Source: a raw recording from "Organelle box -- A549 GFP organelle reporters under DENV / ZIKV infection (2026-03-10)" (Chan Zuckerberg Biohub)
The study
Live A549 human lung adenocarcinoma cells, each well carrying one GFP-tagged organelle marker, are imaged in 3D every 6 h on a spinning-disk confocal, uninfected or infected with Dengue or Zika virus.

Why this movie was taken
It is one field of a systematic collection, not picked for any event, and may be uneventful. This is well D3, to which Zika virus was added; the ACTB set has 15 Zika fields (D3), 16 Dengue fields (C3) and 31 uninfected fields (A3, B3). Left: GFP-tagged ACTB, a marker for the actin cytoskeleton, as a maximum projection that may not span the cells' whole depth (gamma 0.7; brightest parts can saturate). Right: label-free phase, one plane, reconstructed from brightfield. Four frames, at 0, 6, 12 and 18 h after the first; filming began an unspecified few hours after virus was added, dose not given. Scale 0.353 µm per pixel. No channel reports which cells are infected. Cells can move, divide or detach unseen between frames. Bleaching, drift and focus are uncorrected. Fields of one well may overlap and are not independent replicates.

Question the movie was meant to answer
Do the actin marker, cell shape or cell number change over 18 h in a Zika-virus well, and does any change differ from uninfected or Dengue wells?

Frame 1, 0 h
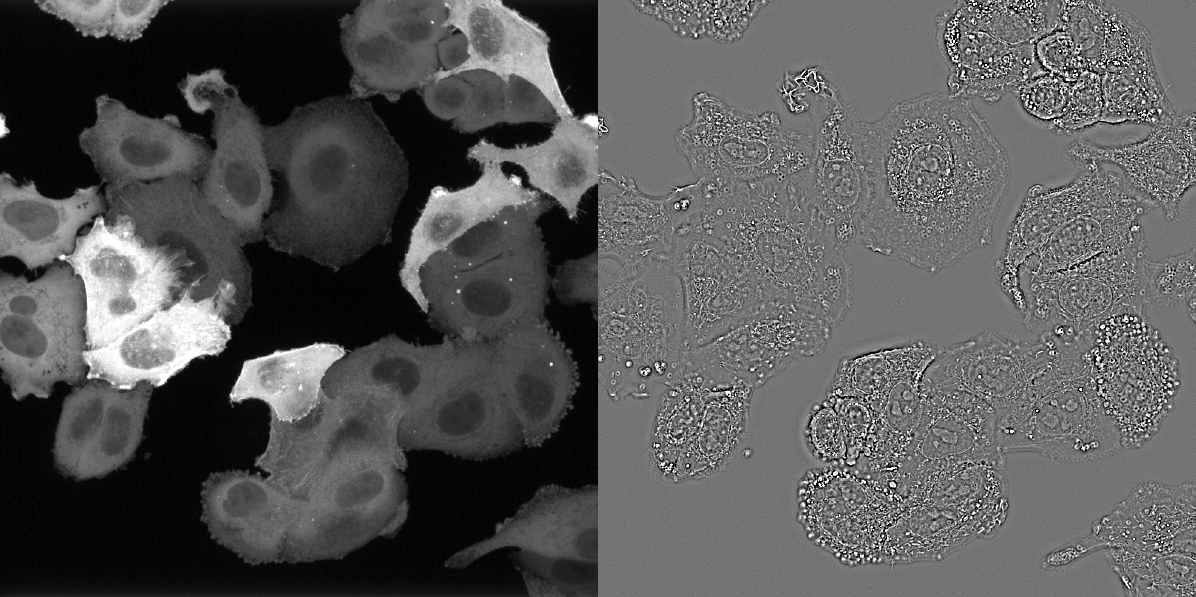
These A549 lung epithelial cells build their shape from actin, which cycles between soluble monomers and filaments. Filaments form the cortex, push out lamellipodia and filopodia, and, with myosin, pull on the substrate and neighbours. Zika virus enters by endocytosis and replicates on remodelled ER; in other work it also reorganises the cytoskeleton [PMC10766649], and one strain began to round A549 cells about a day after infection and had detached them by about 60 h [PMC9431523]. The experiment asks whether actin, shape or cell number changes along that course.

At this first time point the cells are mostly attached and well spread, in subconfluent islands with free substrate between them. Much of the tagged actin looks diffuse in the cytoplasm and lower in nuclei, as expected of a large monomer pool, though a projection can blur fine filaments. The brightest cells show spiky protrusions and fine fibres, some reaching over a dim neighbour. Expression differs greatly between adjacent cells, probably reflecting unequal tag expression rather than infection; at the extreme, a compact two-nucleus pair at the lower island's edge is plain in phase but carries no detectable tagged actin, so the marker misses some cells. Several cells hold two nuclear profiles, one sometimes much smaller, suggesting earlier division errors, common in cancer lines. A few have scalloped margins and beaded, granular rims in phase, consistent with blebbing or vesicles. Uninfected wells of this set show both two-nucleus cells and beaded rims at the same time point, so neither marks infection, and this frame has no pre-virus baseline.

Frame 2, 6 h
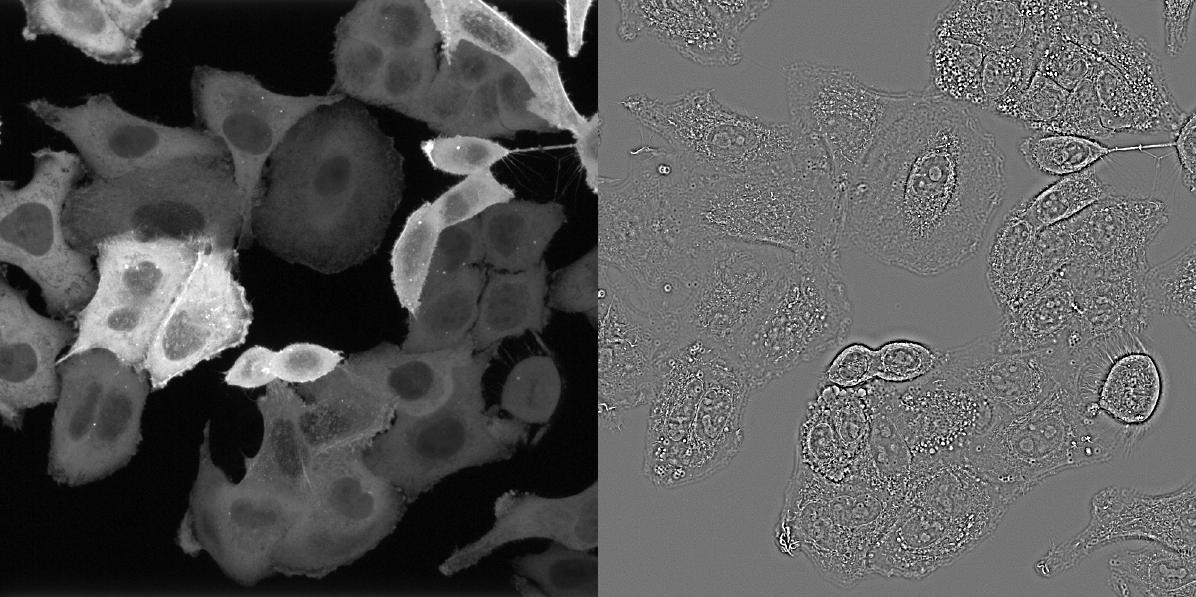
The population is dividing briskly, with no sign yet of virus-driven cell loss. The bright cell above the lower island has been replaced by two compact, abutting bright cells, most simply daughters of a division between frames. The bright crescent-shaped cell near the right edge likewise now has two nuclei on either side of a waist, and the two dim cells beneath it have become four smaller ones. Just above them, where a single bright cell stood, a compact spindle-shaped cell is joined to a neighbour by a straight strand roughly 24 µm long with small swellings, probably a late division bridge, although a stretched retraction fibre is possible. One cell beside the lower island is caught in metaphase: it has rounded up on radial retraction fibres, its nuclear outline is gone, and a narrow plate that excludes actin crosses its middle.

Elsewhere, the two brightest cells have withdrawn much of their spiky fringe over the dim neighbour, and a cell that had a curled, ruffled tip has respread, consistent with ordinary protrusion turnover. The beaded outer rim of the lower island has largely smoothed, so that blebbing was reversible there, weakening it as a sign of progressive infection damage; the untagged pair and one cell inside the island are still beaded.

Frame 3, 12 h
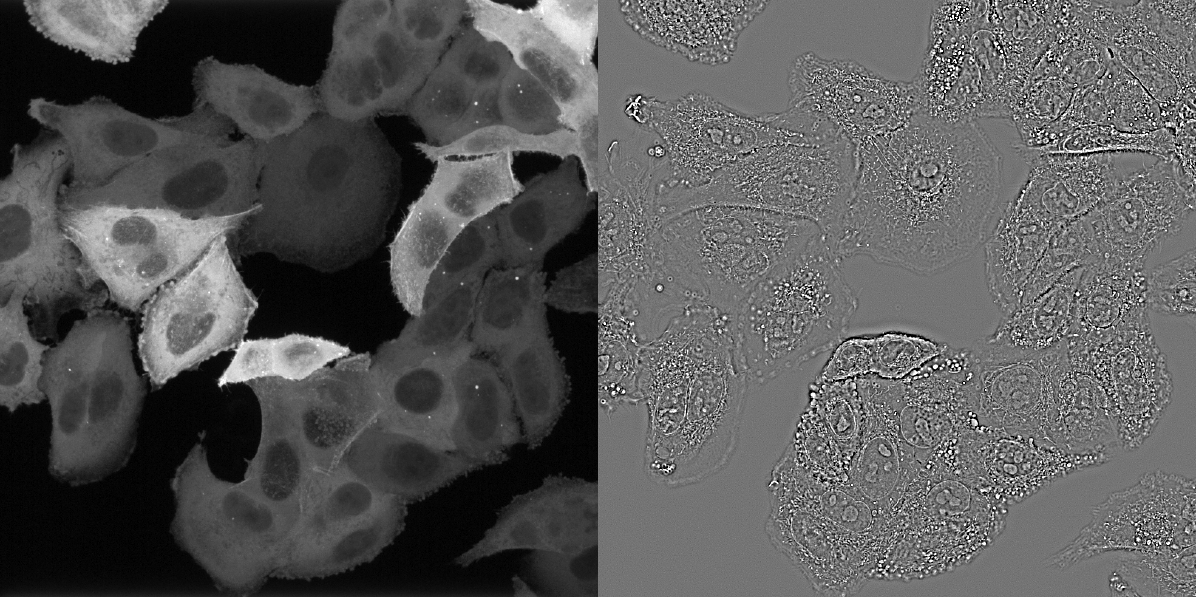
The population is still proliferating, and its new cells are spreading back onto the substrate, so cell-covered area has grown from about 65% of the field at 0 h to about 75%. Two flattened, similarly dim cells lie side by side where the metaphase cell stood, so that division has probably been completed. The compact bright pair has also flattened and keeps only a faint seam between its two nuclei, as expected of daughters rebuilding adhesions. The crescent-shaped pair has lost its waist, and its two nuclei now sit within one smooth outline with no visible boundary; the daughters may be closely apposed, or cytokinesis may have failed and left a binucleate cell. The spindle-shaped cell has stretched out along its neighbour and its strand is gone, which does not settle what the strand was.

The bright binucleate cell has become triangular, with actin-rich concave edges and a drawn-out tip, probably reflecting contractile tension between adhesion points. Its bright neighbour has partly separated, and knobbly projections line its rim. Beaded margins have reappeared on the lower island, including on one daughter of the divided cell, so they fluctuate rather than simply resolving. With no clear cell loss, none of this identifies a Zika effect; general dimming of weak cells could be bleaching, focus or thinning.

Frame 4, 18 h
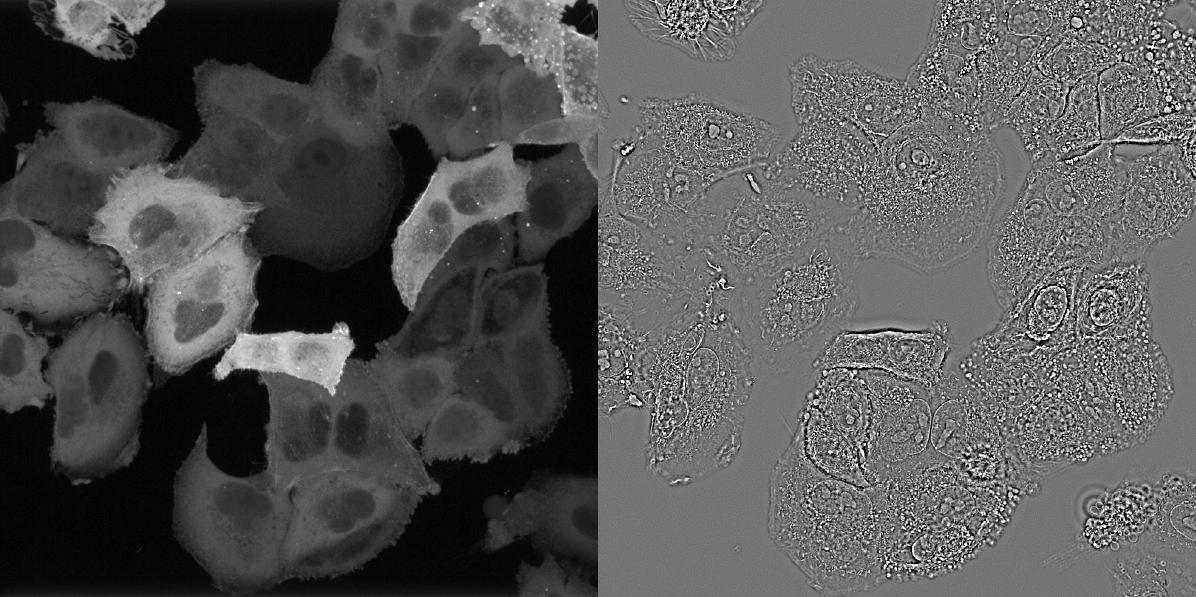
Two neighbouring dim cells near the right, products of the earlier divisions, have reorganised their interiors. A wide zone around each nucleus now excludes tagged actin: its signal is roughly half that of the peripheral cytoplasm and lower than in the nucleus, whereas at 12 h cytoplasm rich in actin reached the nucleus. Actin remains along the cell edges and shared junction. Something has displaced cytosol from around the nucleus; expanded ER or vacuoles would do so. In other cells Zika gathers ER into large perinuclear replication compartments from about 16 h after infection [PMC10754076], and it can swell ER into vacuoles [PMC6971992]. That makes these two cells the best candidates here for an infection effect, although neither ER nor virus is labelled.

One cell is clearly failing. The cell in the lower right corner, flat with a drawn-out tail at 12 h, has given way to a compact, knobbly granular mass with a smooth round bleb and trailing fibres, its actin signal dim and lobed, as in a dying cell. The upper left cell has also retracted onto radial fibres, leaving lacy holes in its margin; death, stress or early mitotic rounding all fit, and the field edge cuts it off. The bright upper right cells are studded with round, actin-containing bodies about 2 µm across, matching beads in phase, probably surface blebs. Most cells stay spread, but covered area has stopped rising.

Elsewhere, actin is still turning over: the triangular cell has lost its taut edges and respread with a spiky fringe, suggesting reduced tension and renewed protrusion. Late Zika damage could explain the failing cell, but with infection unmarked, so could ordinary death.

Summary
A549 cells hold their shape by balancing actin-driven protrusion, contractile tension and adhesion. They dismantle much of this balance to divide and rebuild it afterwards. At 0 h they formed spread, subconfluent islands with very uneven tagged actin, including a pair with none detectable. By 6 h several cells had divided, and a cell at the lower island's edge was in metaphase on retraction fibres. By 12 h flattened neighbouring cells had taken their places. Meanwhile spiky fringes came and went. The bright binucleate cell drew into a taut triangle at 12 h and had respread by 18 h, so its change in shape was reversible. Two changes appeared only at 18 h: two neighbouring dim cells developed wide perinuclear zones that exclude actin, and a lower-right cell contracted into a granular, blebbed mass, most likely dying. An upper-left cell had also retracted, from injury or early mitosis. Most cells remained attached, so growth, actin turnover and limited late change coexisted.

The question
All three features changed within this field. Shape changed throughout. Cell number rose through division between 0 and 12 h, although I made no full count and cells cross the field edge; cell-covered area grew from about 65% to 75% by 12 h and then held at 74%. Actin was redistributed in individual cells at 18 h, most distinctively as perinuclear exclusion.

The difference between conditions is only suggestive. In three uninfected fields covered area was still rising between 12 and 18 h (by 7 to 12%), whereas it was flat or slightly down in this field, a second Zika field and one Dengue field; this field and the Dengue one started more crowded, which could also slow growth. Perinuclear actin-poor zones or vacuoles, and contracted granular or blebbed cells, appeared at 18 h in the second Zika and the Dengue field and were not evident in the uninfected three. Median tagged-actin signal fell about 23% here, against 0 to 13% in uninfected fields, but only 2% in the second Zika field, so dimming is not a consistent effect. Beaded rims, two-nucleus cells and mitotic rounding also occur without virus. These are a few fields from single wells, infection is unmarked and no pre-virus frame exists, so none of this can be assigned to Zika, nor Zika told from Dengue. Counting actin-poor zones in all fields, with viral staining, would be decisive.

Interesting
1. Two dim neighbours from the earlier divisions gained actin-poor perinuclear zones together between 12 and 18 h. These may be ER-rich viral replication compartments or early vacuoles, which other work describes for Zika [PMC10754076, PMC6971992]; stress swelling is an alternative. Confidence is high for the exclusion and low for its cause. ER and double-stranded RNA labels in the same cells would test it.

2. The cell at the right end of the lower island had a heavily beaded rim at 0 h, and probably the same cell was in metaphase at 6 h and had divided by 12 h, when one daughter was beaded again. Such beading is therefore compatible with proliferation. Confidence is moderate because tracking has 6 h gaps. Minute-scale imaging with a membrane dye and death marker would distinguish blebs, vesicles and injury.

3. Some cells carried two nuclear profiles across several frames, notably the bright cell that became triangular and a dim cell at the lower left. They may be long-lived products of failed cytokinesis, and one may have formed here: the crescent-shaped cell had two nuclei and a waist at 6 h but no visible boundary at 12 and 18 h. Uninfected fields hold many such cells, so this is probably a property of the line. Confidence is moderate for binucleation and low for cause. DNA and membrane labels with lineage tracking would test it.

4. The large, dim, flat cell kept its broad shape for 18 h without visibly dividing, while its perinuclear granules changed from compact to more dispersed. It could be polyploid or senescent, with reorganising organelles; this is a guess. DNA content, senescence, lysosome and lipid-droplet markers, plus viral staining, would test these ideas.

